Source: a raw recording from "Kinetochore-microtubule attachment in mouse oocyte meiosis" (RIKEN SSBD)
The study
The authors ask how the stability of kinetochore-microtubule attachments is regulated in space and time during meiosis I in mouse oocytes, and how this relates to chromosome (bivalent) stretching and Aurora B/C kinase.

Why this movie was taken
It is one of several recordings of oocytes expressing Hec1-mEGFP and tdTomato-CENP-C; others cover about 5-6 h into meiosis I or are in a folder named meiosis II. The collection appears to compare inner and outer kinetochore markers across stages, but the record does not state its purpose. Left: confocal fluorescence, maximum projection of 17 planes 1.5 µm apart; green is Hec1-mEGFP (outer kinetochore), magenta is tdTomato-CENP-C (inner kinetochore). Right: transmitted light, middle plane only. Each panel is about 27 µm wide (0.060 µm per pixel). There are 16 frames, about 19.5 min apart, from 0 to 292.2 min; two are missing and black. The folder name says the first 5 h of meiosis I, but the stage at the first frame is not recorded. No treatment is stated; the meaning of "Nuf" in the file name is not explained. Projection hides depth, contrast is fixed, bleaching is uncorrected, and whole-field jumps are probably re-centring. Microtubules and DNA have no dedicated marker.

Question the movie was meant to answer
Where are the inner and outer kinetochore markers during early meiosis I, and do their signals, positions and spacing change over time?

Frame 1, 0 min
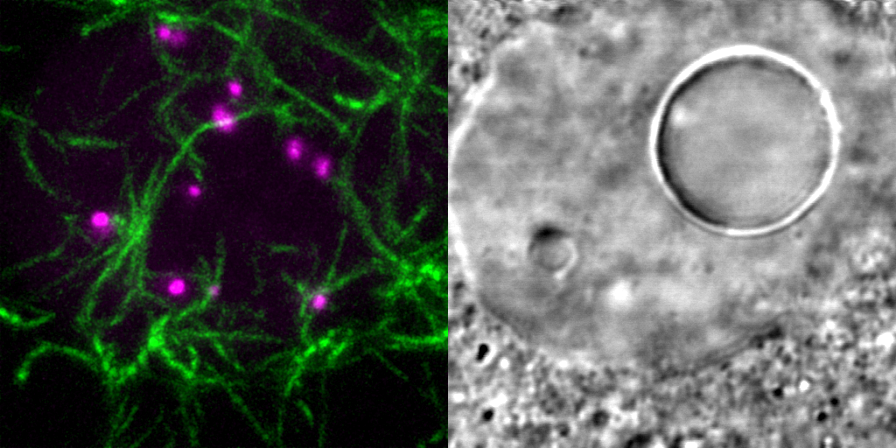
This is a mouse oocyte preparing for its first meiotic division, in which 20 bivalents, each a pair of homologous chromosomes joined by crossovers, must be pulled apart. CENP-C sits on centromeric chromatin as part of the inner kinetochore. Hec1, in the NDC80 complex, forms the outer layer that grips microtubules. Known work shows that oocytes build their spindle without centrioles and that stable attachments form over hours, so the recording can ask when Hec1 joins CENP-C and whether the paired kinetochores are later drawn apart.

At this moment the oocyte is still in prophase, with an intact nucleus (germinal vesicle): its smooth, organelle-poor interior holds a nucleolus about 11 µm wide and a smaller nucleolus-like body, and granular cytoplasm stops at its border. CENP-C already marks roughly ten spots, fewer than the 40 expected homologous centromeres, so several probably cluster in each. Hec1 shows no clear kinetochore foci. It lies along curved filaments and bundles around the nucleus, most likely cytoplasmic microtubules coated by expressed Hec1, although no tubulin marker confirms this. Filaments crossing CENP-C spots may simply overlap in projection. The simplest reading is that the nuclear envelope still keeps most Hec1 away from centromeres that already carry CENP-C.

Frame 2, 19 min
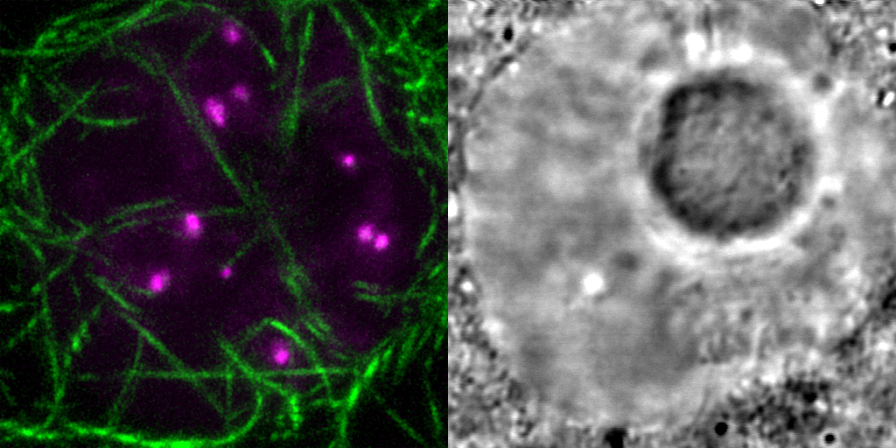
The oocyte has begun loading Hec1 onto its centromeres while its nucleus still looks closed. Hec1 now forms weak foci at most of the CENP-C spots, at least five of them well clear of any filament, where almost nothing was detectable at 0 min. The envelope still holds soluble CENP-C inside with a sharp edge, and the smooth interior still excludes granular cytoplasm, so Hec1 has probably been imported, or is leaking in through pores that are starting to open. In earlier work on mouse oocytes, Hec1 lay mostly outside the germinal vesicle and was clear at kinetochores only after breakdown (PMC3659288), so expressed Hec1 may make this early step easier to see.

The nucleolus may be starting to come apart, as mouse oocyte nucleoli do around breakdown: its smooth rim has become ragged, its interior mottled, and it measures roughly 9-10 µm across, although a changed plane could contribute. CENP-C remains in about ten spots, so centromeres are still clustered, but its nucleoplasmic haze has become patchy, perhaps as it begins to coat condensing chromatin. The filaments have rearranged around the nucleus, and those crossing it probably lie above or below.

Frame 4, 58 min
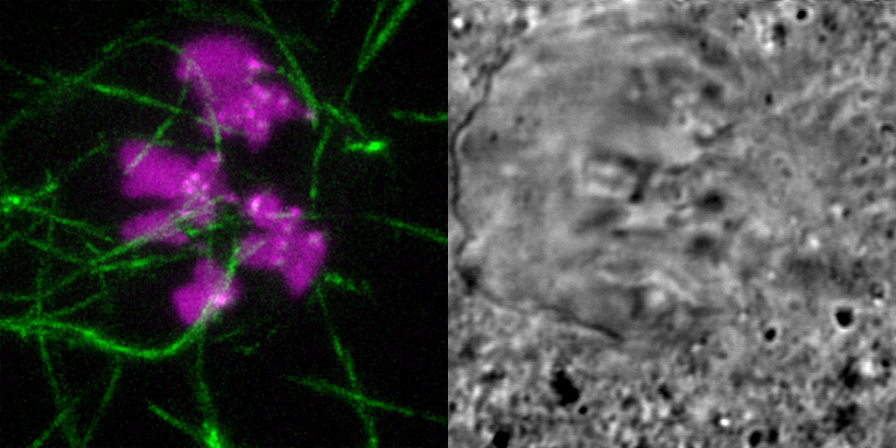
The oocyte has gone through nuclear envelope breakdown between 19 and 58 min, with the exact moment lost in the gap. Its nucleolus has disappeared, supporting the earlier reading of disassembly. Granular cytoplasm has moved into one side of the former nucleus, while a wrinkled line, probably an envelope remnant, still bounds the other.

CENP-C now outlines four or five broad masses studded with brighter foci, and its faint nucleoplasmic haze is gone. The masses are probably condensed bivalents gathered into groups, with excess CENP-C coating chromatin as well as centromeres. The more numerous, smaller foci suggest that the prophase centromere clusters are separating.

Hec1 continues to join these foci: it is visible at many of them, including foci on the upper and lower masses that lie away from any filament, so outer-kinetochore assembly that began before breakdown is under way. Hec1-coated filaments have lost nearly half their length in the field, and those left run between and across the chromosomes, which is consistent with microtubules reaching them. Projection overlap means attachment is not established, and no spindle poles are evident.

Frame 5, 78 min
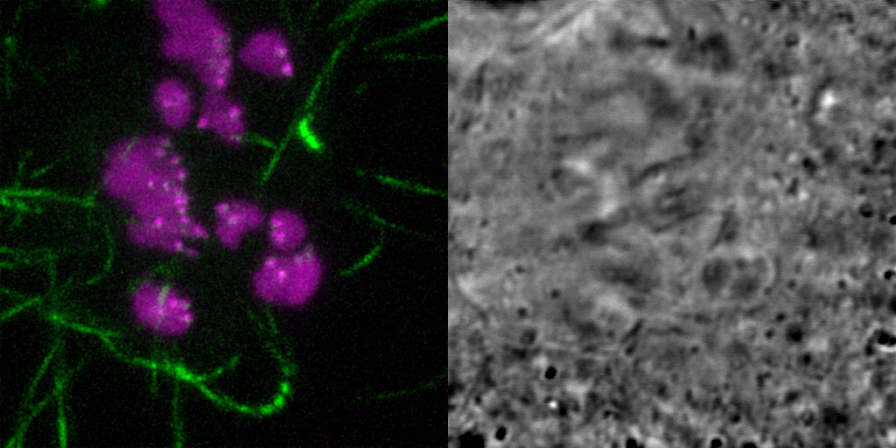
The chromosomes are separating out of their prophase groups, while the long filaments that crossed them have largely withdrawn. The four or five broad CENP-C masses are now about nine more compact bodies; the smaller ones, 2-4 µm across, may be single bivalents or small groups, while one 6-7 µm mass clearly holds several. CENP-C foci are smaller and more numerous, with a row along the large mass's inner edge, so centromere clusters are still being resolved. That inward bias may be inherited from clustering around the lost nucleolus.

Outer-kinetochore loading is well under way: about two-thirds of the CENP-C foci now carry Hec1 above its surroundings, and the row on the large mass is matched by a row of Hec1 foci. Few Hec1-coated filaments now cross chromosomes, so the earlier contacts were probably not lasting attachments. Filament length in the field has more than halved since 58 min while kinetochore Hec1 has not fallen, so bleaching alone does not explain the loss; rising CDK1 activity probably makes interphase microtubules less stable. The envelope remnant is no longer visible, and no bipolar spindle has formed.

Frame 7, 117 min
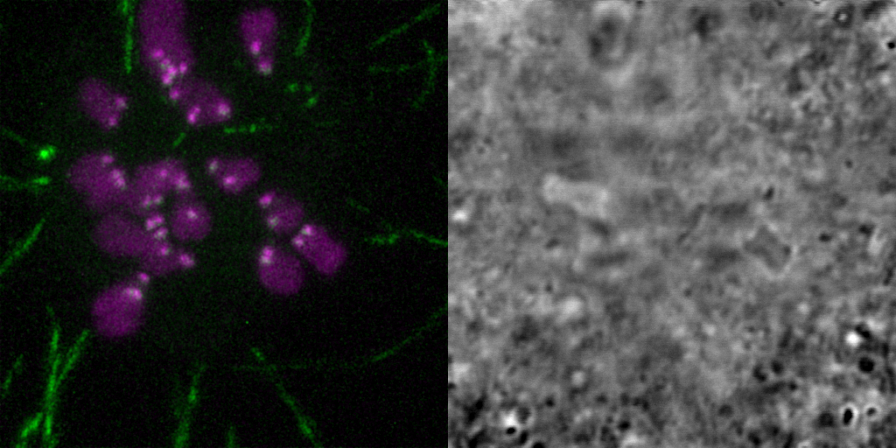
The oocyte has individualised most of its bivalents and given nearly all visible centromeres an outer kinetochore. Most of the roughly 35 CENP-C foci now carry Hec1, at about twice the 78 min level. The largest CENP-C mass was still joined at 97 min but has resolved into about five or six rounded bodies, and another mass has split in two, although some bodies still overlap.

Many bodies carry two CENP-C foci about 0.9-1.4 µm apart at one end, as expected for the homologous, end-placed mouse centromeres of an unstretched bivalent. Most foci face the open middle of the group.

Hec1 also forms a faint, rounded haze about 20 µm across around the chromosomes, several times above the surrounding cytoplasm. It probably marks the early microtubule ball, which in mouse oocytes is spherical and holds the chromosomes inside it (PMC3659288), although soluble Hec1 in an organelle-poor region could contribute. The long Hec1-coated filaments mostly stop at its edge, and nothing shows bipolar pulling. CENP-C has faded on chromatin while its foci have not dimmed, so bleaching alone cannot explain it and protein is probably leaving the arms.

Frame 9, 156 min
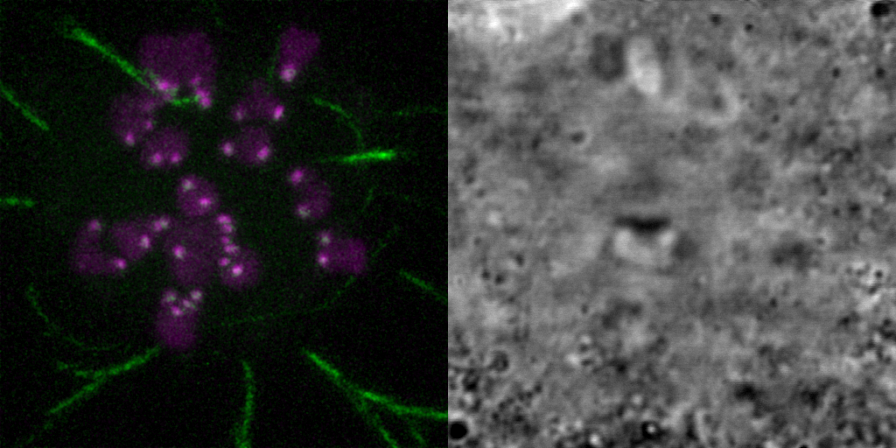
The homologous kinetochores of several bivalents are moving apart, a first hint that the chromosomes are coming under force. Two neighbouring bivalents at the edge of the group, probably the same ones throughout, widen their CENP-C spacing in steps, from about 1.3 to 1.7 to 2.1 µm and from about 0.9 to 1.1 to 1.3 µm. Elsewhere, some paired foci now sit on opposite sides of a chromosome body instead of together at one end.

Early microtubules may be pulling or pushing the homologues while crossovers hold them together, but rotation within the projection could also widen a pair. Pairs do not share one axis, so this is not yet bipolar stretching.

Hec1 remains pale beside many CENP-C foci without clearly increasing, so loading persists but attachment is unproven. Most foci still face the open middle, while Hec1-coated filaments remain largely peripheral, apart from a bundle overlapping the uppermost chromosomes. CENP-C on chromatin keeps fading, partly perhaps through bleaching.

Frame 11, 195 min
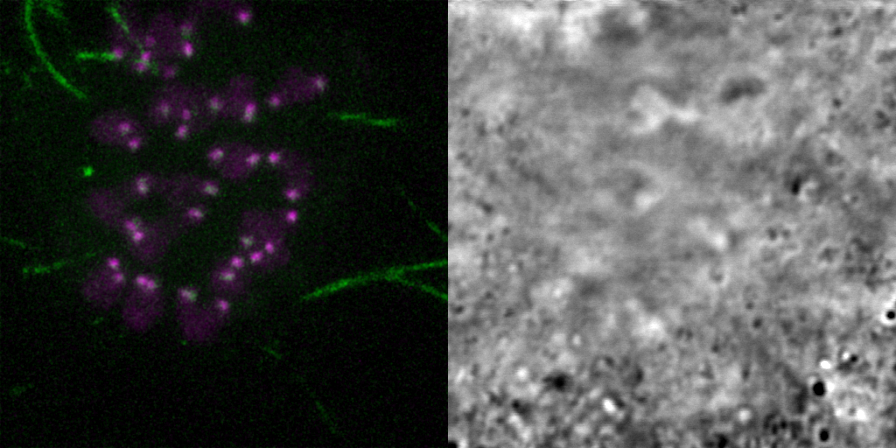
The bivalents have rearranged into a more ordered array. About half of them curve around a chromosome-free space roughly 5 µm across, with many CENP-C foci along its inner edge and chromosome arms pointing outward, while the rest lie in rows beyond. In other mouse oocytes, bivalents gather into such a belt around the forming spindle about 2.5 h after envelope breakdown, before they bi-orient (PMC4319955); this oocyte is 2.3-2.9 h past breakdown, so that is probably what is happening, although the projection could exaggerate the ring. The Hec1 haze, some 20 µm or more across, surrounds the array and is probably the microtubule mass, but it shows no poles.

About 39 CENP-C foci can now be picked out, close to the 40 homologous centromeres expected, so the prophase clusters have essentially resolved. Apparent pairs still range from about 0.7 to nearly 3 µm apart and share no axis, so any pulling remains uneven. Bivalents cannot be matched individually to 156 min, leaving the earlier widening untested.

Hec1 accompanies nearly all foci at about the same level as at 156 min, so loading appears to have levelled off, while its remaining filaments are mostly peripheral.

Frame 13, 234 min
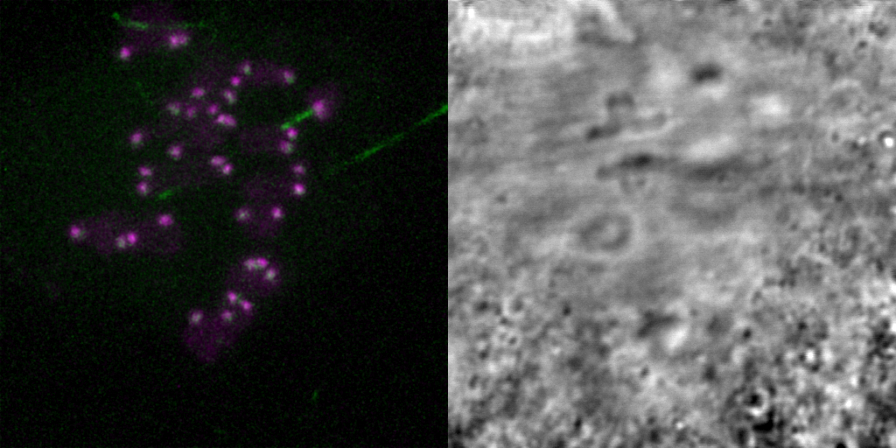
The microtubule mass around the bivalents is probably gaining a spindle axis. From 214 min, transmitted light shows fine parallel streaks in the organelle-poor zone, and the Hec1 haze has become a blunt oval of about 24 by 19 µm whose long axis lies within about 10° of them. They are probably spindle fibres, although the oval is cut by the field edge and no poles are resolved.

The bivalents have left the ring-like arrangement, whose chromosome-free centre was already gone by 214 min, and lie in an irregular band about 21 µm long running across the streaks. The band is no longer than the array was at 195 min; it has the orientation expected of a prometaphase belt around the spindle's middle seen from the side, so the ring may partly have been another view of it.

A few apparent CENP-C pairs lie roughly along the streaks, about 2-2.5 µm apart, as early bi-orientation would predict. Others remain only about 1 µm apart and cross that direction, so stretching is neither uniform nor aligned.

Hec1 marks essentially all CENP-C foci. Its long filaments are fewer; one short filament meets an outlying focus, but overlap could mimic attachment.

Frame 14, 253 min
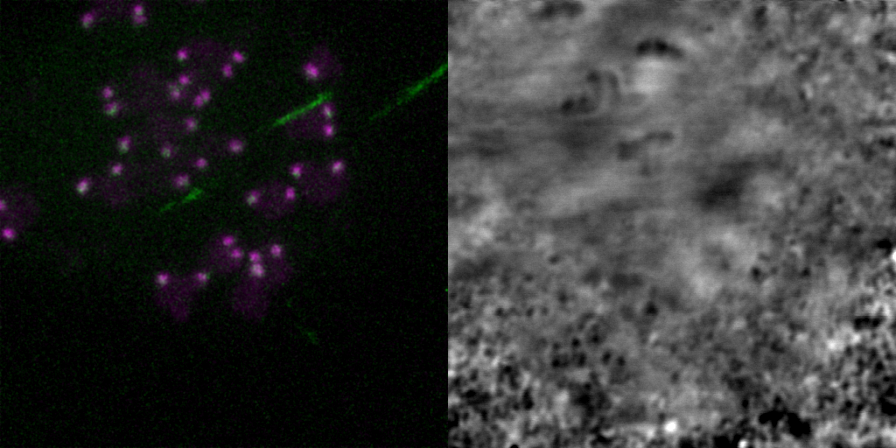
Several bivalents share a pulling axis, as expected while a spindle is being built around them. Three on one side of the array now hold their two CENP-C foci about 2.2-2.5 µm apart and nearly parallel, within about 15° of the fine streaks in the organelle-poor zone. Two of them are probably pairs seen at 234 min, then 1.9-2.1 µm apart, and one has widened by about 0.5 µm; another, outlying pair stays near 3 µm. Their arms bulge to one side, so homologues probably remain joined by crossovers while their centromeres are drawn apart. Other apparent pairs stay near 1 µm and many lie across the streaks, so bi-orientation is partial at best.

One bivalent now lies some 4-5 µm beyond the rest along the streak direction, at the field edge. The remaining array is no broader than before and the Hec1 haze has not lengthened measurably, so this looks like a single chromosome out of line, not spindle elongation.

Hec1 remains at nearly all foci. The outlying focus that met a filament at 234 min now appears clear of it, favouring overlap or a brief contact over stable attachment.

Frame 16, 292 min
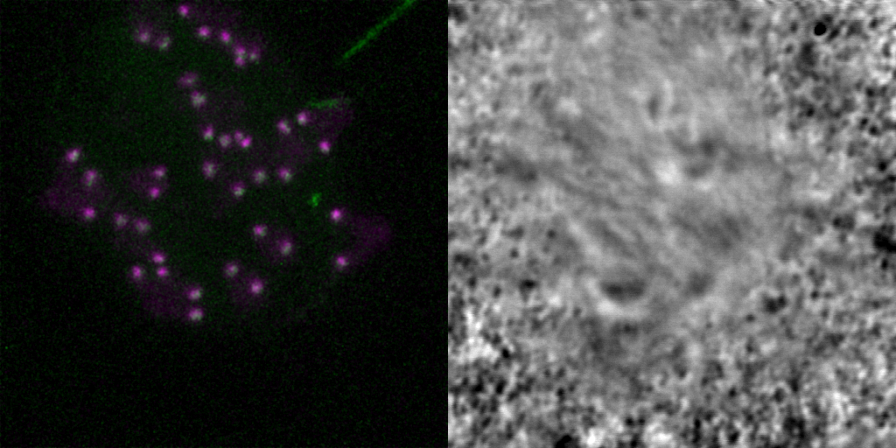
The oocyte is still building its spindle, and its bivalents are not yet lined up on a plate. The fine streaks and the long axis of the Hec1 haze have both swung by roughly 60° since 253 min and still agree with each other, so the presumed spindle has probably turned, although a tilt in depth could contribute. The haze is still a blunt oval, about 21 by 17 µm within the field, without resolved poles.

Two neighbouring bivalents hold their CENP-C foci about 1.8-1.9 µm apart and another at the edge reaches 2.9 µm; all three lie within about 30° of the streaks, as bi-orientation predicts. Several apparent pairs remain only 1.2-1.4 µm apart at scattered angles, so pulling still looks uneven. Foci spread about 18 µm along the streaks and 14 µm across them, the opposite of a plate. Many outer bivalents point their arms outward, probably because microtubules fill the middle.

About 39 CENP-C foci are visible, essentially all with Hec1, while Hec1-coated filaments have almost gone. Both kinetochore layers are thus in place about four hours after envelope breakdown, before uniform stretching. In other mouse oocytes, attachments become detectable after the belt forms, and the most prominent kinetochore fibres appear only late in metaphase I (PMC4319955).

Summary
Meiosis I must separate 20 crossover-linked bivalents, so each homologous centromere needs a kinetochore that can grip microtubules. At 0 min the oocyte is in prophase: CENP-C already marks about ten clustered centromere spots, while Hec1 lies on cytoplasmic filaments, probably microtubules, with at most a trace at centromeres. By 19 min Hec1 forms weak foci at most CENP-C spots while the nucleus still holds soluble CENP-C. The envelope breaks down between 19 and 58 min, and the nucleolus disappears. Bivalents then emerge from four or five chromosome masses and are mostly individual by 117 min, when most of about 35 foci carry Hec1. A diffuse Hec1 haze, probably the early microtubule ball, surrounds them. A few paired centromeres widen by 156 min, a possible first sign of force. Bivalents form a ring at 195 min, probably a prometaphase belt, then a band across fine, spindle-like streaks from 214 min, as the haze becomes oval along the streaks. The presumed spindle turns by about 60° between 253 and 292 min. At the end, bivalents are neither aligned on a plate nor uniformly stretched.

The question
The movie answers this largely for position and partly for spacing. CENP-C marks centromeres throughout. Hec1 joins them in late prophase (compare 0 and 19 min), reaches about two-thirds of foci by 78 min, roughly doubles by 117 min, then stays nearly level, with perhaps a slight rise by 292 min. CENP-C foci rise from about ten to about 35 by 117 min and 39 by 195 min as clusters separate. Spacing between apparent homologous pairs grows from about 0.9-1.4 µm at 117 min to 1.2-2.9 µm at 292 min, but unevenly; the wider pairs tend to follow the streaks from 234 min. Projection, rotation and uncertain pairing limit these values. Hec1-to-CENP-C distance within a kinetochore was not measured, and attachment cannot be judged without labelled microtubules.

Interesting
1. Hec1 coats long filaments whose total length in the field falls from nearly 290 µm at 19 min to about 30 µm at 117 min and almost none at 292 min. Excess Hec1 may bind, and perhaps stabilise, interphase microtubules that are lost as CDK1 activity rises. Kinetochore Hec1 does not fall meanwhile, so bleaching alone is not the cause, though re-centring changes which filaments are in view. Test with a tubulin marker, lower expression, a microtubule-binding Hec1 mutant and CDK1 inhibition.

2. CENP-C coats chromosome bodies strongly at 58 min, when its nucleoplasmic haze is gone, then fades there by well over half while foci keep their brightness. Surplus protein may bind condensing chromatin and later leave or move to centromeres. Bleaching alone would have dimmed both, so selective loss is likely, although an overexpression artefact is possible. Two sister oocytes show the coat too. Test with endogenous tagging, antibody staining and photobleaching recovery.

3. Centromeres face the middle of the chromosome group by 117 min, before spindle streaks appear but with the Hec1 haze already around them. This may be inherited from clustering around the nucleolus or produced by early microtubules. The bias is fairly clear and recurs in one sister oocyte; its cause is uncertain. Test with nocodazole from before envelope breakdown, or by removing the nucleolus.

